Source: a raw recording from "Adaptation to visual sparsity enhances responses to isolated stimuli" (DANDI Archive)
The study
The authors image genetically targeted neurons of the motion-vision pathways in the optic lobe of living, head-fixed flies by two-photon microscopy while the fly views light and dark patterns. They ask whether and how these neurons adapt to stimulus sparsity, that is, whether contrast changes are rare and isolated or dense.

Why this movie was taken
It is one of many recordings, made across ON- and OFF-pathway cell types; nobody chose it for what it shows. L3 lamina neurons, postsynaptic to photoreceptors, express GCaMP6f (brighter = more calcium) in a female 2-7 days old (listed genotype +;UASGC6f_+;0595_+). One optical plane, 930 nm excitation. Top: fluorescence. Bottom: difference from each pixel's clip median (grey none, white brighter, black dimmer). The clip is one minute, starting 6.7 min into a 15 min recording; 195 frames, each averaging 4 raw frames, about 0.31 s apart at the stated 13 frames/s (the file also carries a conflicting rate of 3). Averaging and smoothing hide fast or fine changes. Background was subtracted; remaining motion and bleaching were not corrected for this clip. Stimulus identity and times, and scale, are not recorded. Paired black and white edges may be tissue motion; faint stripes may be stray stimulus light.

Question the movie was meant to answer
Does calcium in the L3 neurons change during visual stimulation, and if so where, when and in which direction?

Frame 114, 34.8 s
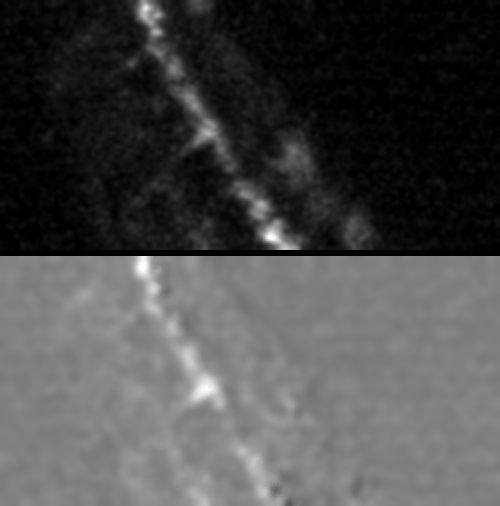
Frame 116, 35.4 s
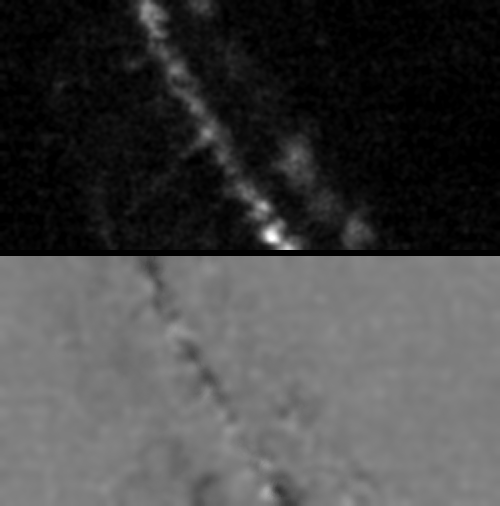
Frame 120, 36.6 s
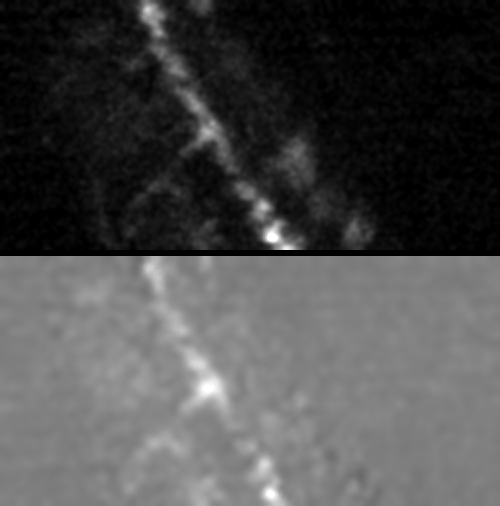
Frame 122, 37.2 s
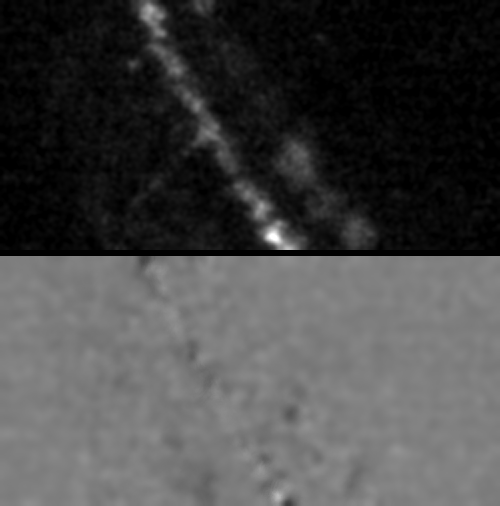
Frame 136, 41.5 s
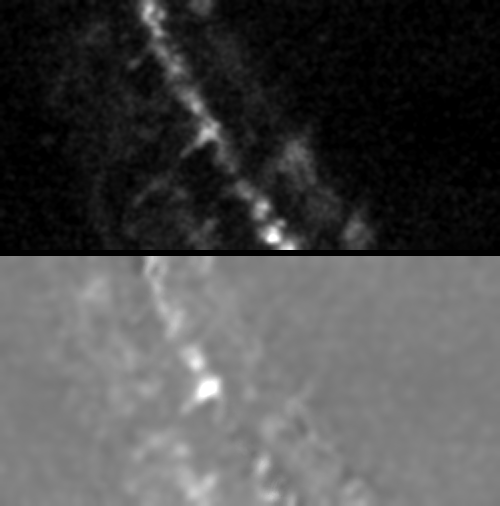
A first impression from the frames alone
A branched, calcium-modulated process leaves the row at one terminal. At 57.8 s a process runs obliquely from the spur terminal and forks at its far end, and at 54.5 s it joins an arch. It brightens with that terminal and darkens with it at 29.5 s and 47.7 s. In established anatomy L3 axons arrive from the lamina and end in M3 without a long forked branch beyond it. If this is the proximal side, the process is probably an off-target neuron or an unusual L3. If it is the distal side, it may be the incoming axon crossing others. The terminal that changes most is therefore also the one whose identity is least certain.

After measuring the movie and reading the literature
Extra fibres beside fly visual nerve endings
In a fly brain labelled to show one cell type's nerve endings, a thin fibre meets the row of endings and flickers with it; fibres on the same side were seen in both other flies checked, so it is more likely an unintended labelled neuron than a rare odd ending, but its identity is untested.

L3 neurons bring photoreceptor signals from the lamina to layer M3 of the medulla, where their endings form a row (established anatomy). The first reader saw a branched fibre at one ending and doubted that ending's identity.

What was not testable comes first. With one optical plane, no scale, no neuropil marker and no stimulus times, I could not test which cell the fibre belongs to, whether it touches the ending in depth, or which side is distal.

The fibre is seen. It exceeds parallel control paths at 23-25 of 25 points in bright frames and 24-25 of 25 in dim ones. It brightens and dims with the row, r 0.82-0.86 with the spur against 0.01 in dark field. The spur does show the largest relative change on the row. Four-frame averaging, smoothing and a one-plane view cannot create the fibre or its modulation, but they can merge crossing fibres, hide a gap in depth and mix fibre with ending; one minute of fifteen samples little. The last frames, from about 190, include tissue or focus change.

The link to this one ending is weak: the upper neighbour predicts the shaft as well, and the spur-specific remainder (0.18-0.37) is matched by separate structures.

The other L3 flies repeat the pattern: 2 of 2 have extra fibres or profiles on that side, 1 of 2 with a closely similar oblique fibre. So this is a repeated feature of the three recordings opened, not a single freak.

A timing test split the evidence. Of 14 hand-chosen left-side regions away from the row-contacting segments, 8 lead every row site, including the fork's right arm (40 of 40 sites), which suggests labelled tissue that is not L3 and a fork made of crossing neurites. Against my first reading, 6 of 14 do not, and the seven remaining segments, including the shaft and left arm here, share the row's timing. Row sites also differ among themselves, so lags of a fraction of a frame are suggestive only.

I therefore hold off-target medulla neurons as the best account of this fibre at 55%, with an extra L3 process at 20% and an incoming axon at 18%. The nearest opened result is thin L3 processes toward M6 in rescued dFezf clones (PMC5854465); another L3-labelling line is known to mark medulla neurons (PMC3398394). The source paper was not found and only its abstract was read. What remains is a practical caution for these three recordings: regions drawn where such fibres meet the row may mix signals. A z-stack or sparse labelling would decide.

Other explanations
(a) An extra process of an L3 ending toward deeper layers, about 20%. For: continuous ridge, row-like timing of shaft and left arm, small spur-specific correlation; thin L3 processes toward M6 are printed for rescued dFezf clones. Against: many such fibres in the other two flies; spur-specific correlation is matched by separate structures.
(b) An incoming L3 axon, process side distal, about 18%. For: row-like timing of the segments that meet the row. Against: the rounded bodies (presumed cortex) lie on the other side, nearer the row (about 60 px) than the opposite tissue edge (over 100 px); scattered profiles fill the process side; one long fibre rather than one per column. Orientation is inferred, and a thin section could hide other axons.
(c) Motion, focus, glare, averaging or display making the fibre, about 2%. Against: control-path test in two sets of 40 frames, flat dark field, steady body.
(d) Other, including neuropil crosstalk or glia, about 5%.
The fork as two crossing neurites rather than one branch: about 65%, from timing of the right arm only.

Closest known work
Nearest: PMC5854465 (opened): a thin process from an L3 terminal toward M6 in ~30% of L3 clones of one dFezf rescue experiment, attributed to incomplete growth-cone retraction. Same: thin process from an L3 terminal toward deeper layers. Differs: rescued mutant clones, fixed tissue, 9-9 GAL4, no calcium.
PMC3398394 (opened): NetA/NetB insertion lines (e.g. NP4151-Gal4) label L3 and medulla neurons; Flybow mapping includes Tm types. Same kind: an L3-labelling line that also marks medulla fibres. Differs: not 0595, no imaging of activity.
PMC8967382 (opened): L3-0595-Gal4 used for behaviour, L3-MH56-Gal4 with GCaMP6f for L3 imaging. Same driver name and cell type; the passages read do not describe 0595 expression.
PMC8371135 (opened): Tm9 receives L3 input; 0595 not matched.
PMC11759409, PMC10030108 (search result only): driver images; 0595 not checked.
Left as new: only that extra calcium-modulated fibres appear beside the row in 3 of 3 recordings from this line; I found no printed description of them.

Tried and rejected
Correlation with the spur as proof of continuity: rejected, because neighbours, neuropil and, in the other flies, flank regions (0.31-0.88 with row sites) correlate too.
My first reading that timing marks the fibre as foreign: withdrawn after a check, since the segments that meet the row share its timing in all three flies. My earlier statement that low row sites lead by only 0.01-0.10 frame was too narrow: the lowest sites (y224-242) lead the row mean by 0.18-0.35, so blobB's 0.50 (y232) exceeds its local row by only about 0.15-0.3. The right arm (y191) is better controlled: nearby row sites are at -0.10 to -0.02. Line-scan order cannot give more than 0.25 frame (one raw frame of four), less for same-height sites (inference).
Regions were chosen by hand and many were compared without correction. First registration run failed. Two later searches returned no 0595 expression; search quota ended.

